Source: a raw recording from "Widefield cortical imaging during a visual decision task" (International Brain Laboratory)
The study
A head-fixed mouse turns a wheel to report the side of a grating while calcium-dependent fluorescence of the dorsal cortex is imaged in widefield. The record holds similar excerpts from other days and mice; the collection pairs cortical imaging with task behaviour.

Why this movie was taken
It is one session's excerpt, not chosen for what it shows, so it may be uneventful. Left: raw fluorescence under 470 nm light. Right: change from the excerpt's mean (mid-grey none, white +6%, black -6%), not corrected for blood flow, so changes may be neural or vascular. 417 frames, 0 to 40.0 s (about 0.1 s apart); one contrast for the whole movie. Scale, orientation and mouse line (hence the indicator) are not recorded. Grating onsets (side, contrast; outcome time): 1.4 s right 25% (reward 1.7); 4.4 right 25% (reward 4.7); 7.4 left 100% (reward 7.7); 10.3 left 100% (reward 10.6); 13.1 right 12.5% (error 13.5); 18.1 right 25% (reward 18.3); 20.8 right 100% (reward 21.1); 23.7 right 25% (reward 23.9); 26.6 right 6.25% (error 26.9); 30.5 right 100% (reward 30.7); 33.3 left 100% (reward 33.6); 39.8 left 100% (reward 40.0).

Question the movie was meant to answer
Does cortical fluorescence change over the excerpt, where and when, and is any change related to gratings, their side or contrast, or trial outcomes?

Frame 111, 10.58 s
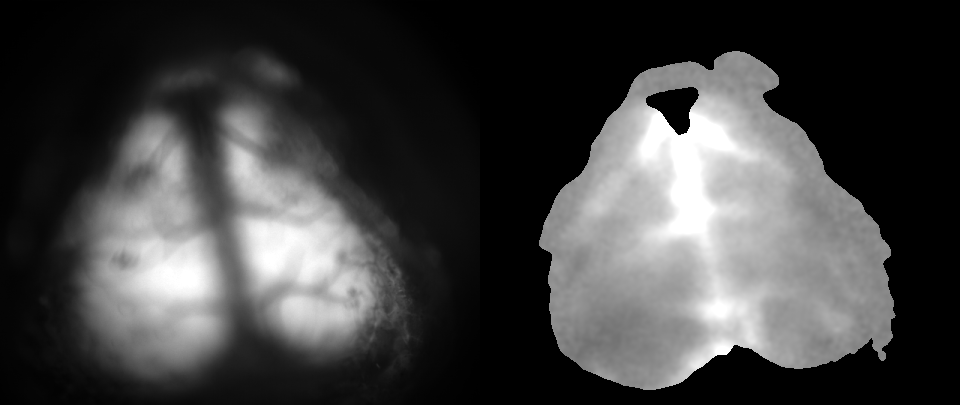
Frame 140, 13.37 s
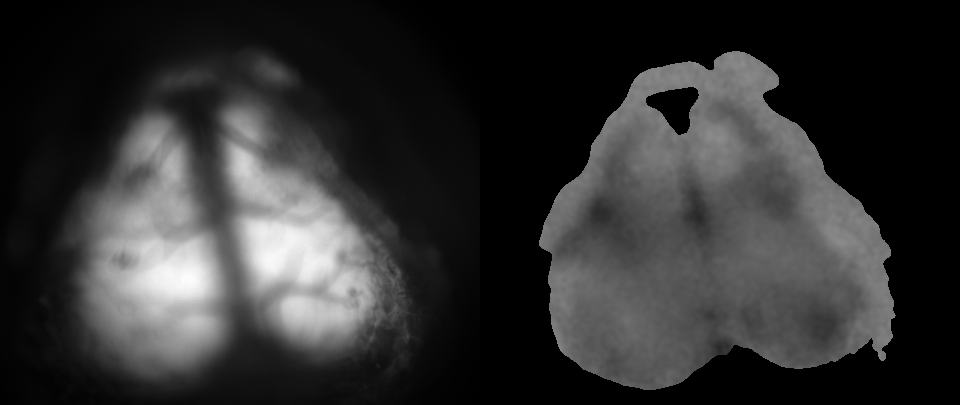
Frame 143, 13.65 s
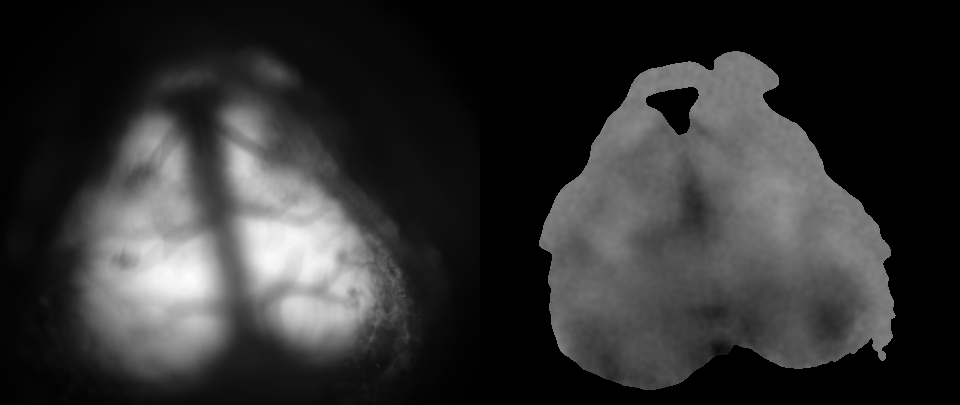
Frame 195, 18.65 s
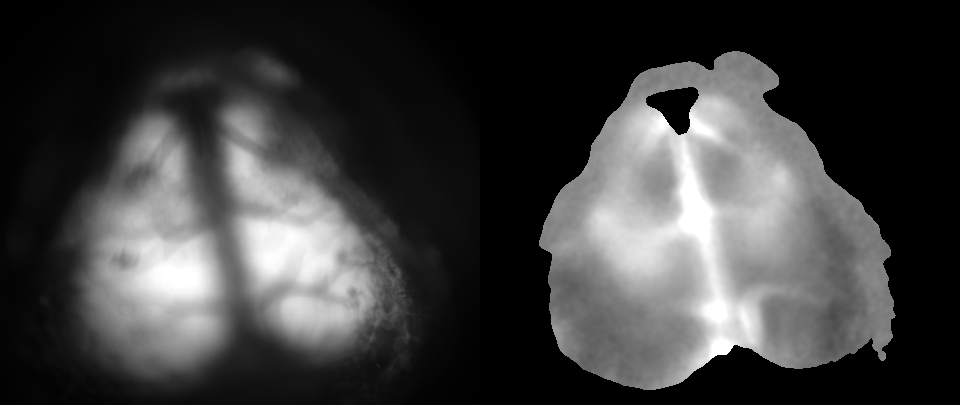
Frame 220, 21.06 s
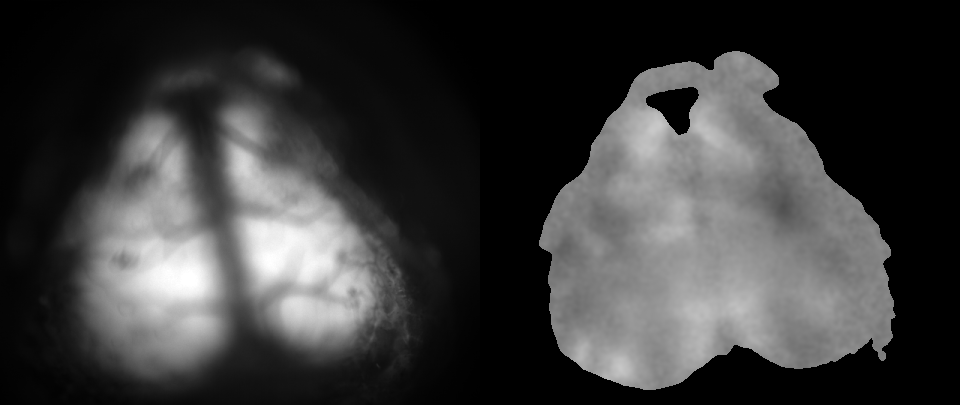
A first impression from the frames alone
A paired medial parietal patch appears about 0.1 s before the venous flip, and also alone. Frames: two compact, roughly mirror patches brighten at 18.27 s while the sinus is still dark; the sinus exceeds +6% at 18.37 s. Medial parietal cortex also brightens at 29.33 s, one frame before the spontaneous flip, and at 33.46 s, before that trial's flip. A similar but broader pair at 15.96-16.15 s and another at 32.21 s occur with no flip. Inference: this could be trunk, hindlimb or posterior parietal activity preceding the body movement that moves the veins, with weaker movements failing to flip them. The order argues against the patch being caused by the venous change.

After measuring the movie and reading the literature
Paired cortical patches do not predict vein brightening
In one trial a mirror pair of spots in medial mouse cortex brightened about a tenth of a second before the midline vein did, but only 2 of 47 vein events in four recordings of this mouse had both spots already lit just beforehand, about what chance would give.

The tests that would decide the biology, haemodynamic correction, atlas registration and body tracking, cannot be run on this record. The timing test could be run, and it came out against the proposed precursor.

In one trial the observation is good. At 18.17-18.27 s, after a right 25% grating and before reward, mirror patches in medial sensorimotor/anterior parietal cortex rise from -1.6% to +4.2% while the rest of cortex reaches only +0.4%. The sinus is at -2.8% and jumps to +19% in the next frame. Image shift is below 0.1 pixel, and the signal survives exclusion of saturated pixels. Subtracting the excerpt mean sets the zero but cannot create a local rise between adjacent frames, and the raw panel shows it. The excerpt is short, and 10 Hz sampling makes any lead under 0.1 s invisible. The two other cited leads, 29.33 and 33.46 s, are broad rises without a compact pair.

Across four movies of this mouse, both patches were lit one frame before 2 of 47 strict sinus onsets. A circular-shift test gives 2 of 46 against 1.6 expected (p 0.49); only 1 of 12 patch events starts 1-3 frames before an onset, 0.94 expected; an injected patch is recovered in 23 of 46. Lead does not scale with flip size (rho -0.02, 54 flips).

Some measurements go the other way. Patch contrast has a small pre-onset rise (median 0.14, p 0.03 uncorrected) and a clear rise at onset itself (median 0.74, 12 of 46 above 1), so patches and sinus share a response to something, plausibly movement. Nor are patches mostly solitary: 6 of 12 lie within about 1 s of a sinus onset (6.4 by chance), 8 of 12 follow a bright sinus within a second, and just one, 38.27 s, is isolated by a second on both sides. The pairs near 16 and 32 s are visible but too asymmetric for my threshold.

I therefore read the patches as brief bilateral activity of a known kind, nearest to the medial bilateral fluctuations of PMC6510533, coinciding once with a venous change that accompanies responses. The venous sign fits the locomotion-linked haemoglobin fall in draining veins of PMC11931294. That the patches are neural, that they are hindlimb or trunk cortex, and that movement drives the veins are inferences. The order at 18.27 s, and the isolated event at 38.27 s, argue that those patches were not produced by the venous change; they do not show that patches precede or predict it. The statistics concern one mouse, FD_21.

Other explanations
1. Specific precursor of the movement that moves the veins (reader): about 7%. For: 18.27 s; the tie at 29.9 s on 04-26. Against: 2 of 47, chance level; 1 of 12 events lead; two of three cited leads fail.

2. Broad movement-related rise of cortex, with the patches as one part, starting with or up to one frame before the flip: about 17%. For: rest of cortex rises from 17.98 s; small pre-rise and clear rise at onset; fits 29.33 and 33.46 s. Against: at 18.17-18.27 s the patches exceed the rest by 2.5-3.8%, so that event has a local part.

3. Haemodynamic signal or spill-over from vessels: about 5%. For: uncorrected data; 8 of 12 patch events have a bright sinus in the second before their start, so a vascular after-effect is possible for those. Against: compact; at 18.17 s and 38.08 s the sinus was dark for the preceding second; FWHM mostly 0.6-1.1 s (one 2.1 s).

4. Motion or focus: about 1%.

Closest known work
Nearest: PMC6510533 (opened in passages). Widefield calcium and voltage in mice in a wheel visual task; ongoing activity largely bilateral, strong in S1 and near the midline. Same: mirror-symmetric medial activity outside stimulus responses. Differs: no sinus comparison. What is left as new is only the negative result that such patches do not forecast the sinus flip in this mouse.

PMC7026117 (opened in passages): spontaneous bilateral limb and whisker motifs with voltage dye. Same: hindlimb motifs without a stimulus. Differs: anaesthesia or quiet wakefulness, no task, no veins.

PMC8324299 (opened in passages): action execution decodable from 100 ms before wheel movement. Same time scale; averages, no paired patch.

PMC11931294 (opened in passages): locomotion quickly lowers haemoglobin in large midline draining and meningeal veins. Same sign as brightening; no cortical precursor tested.

PMC9671502, PMC12871110: search abstracts only, not opened.

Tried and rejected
Patch as consistent precursor. Patch lead predicting flip size. Motion. Saturation or clipping as the cause. My own first wording, that patches mostly occur alone: rejected, since 6 of 12 lie within about 1 s of a sinus onset and 8 of 12 follow a bright sinus within 1 s. ICA: in main no component isolates the pair; descriptive only. FD_14: no clear pair in selected frames. PMC6768091 not in the collection. Searches on sinus pressure gave mostly clinical papers. Could not be run: 405 nm correction, atlas registration, body tracking.

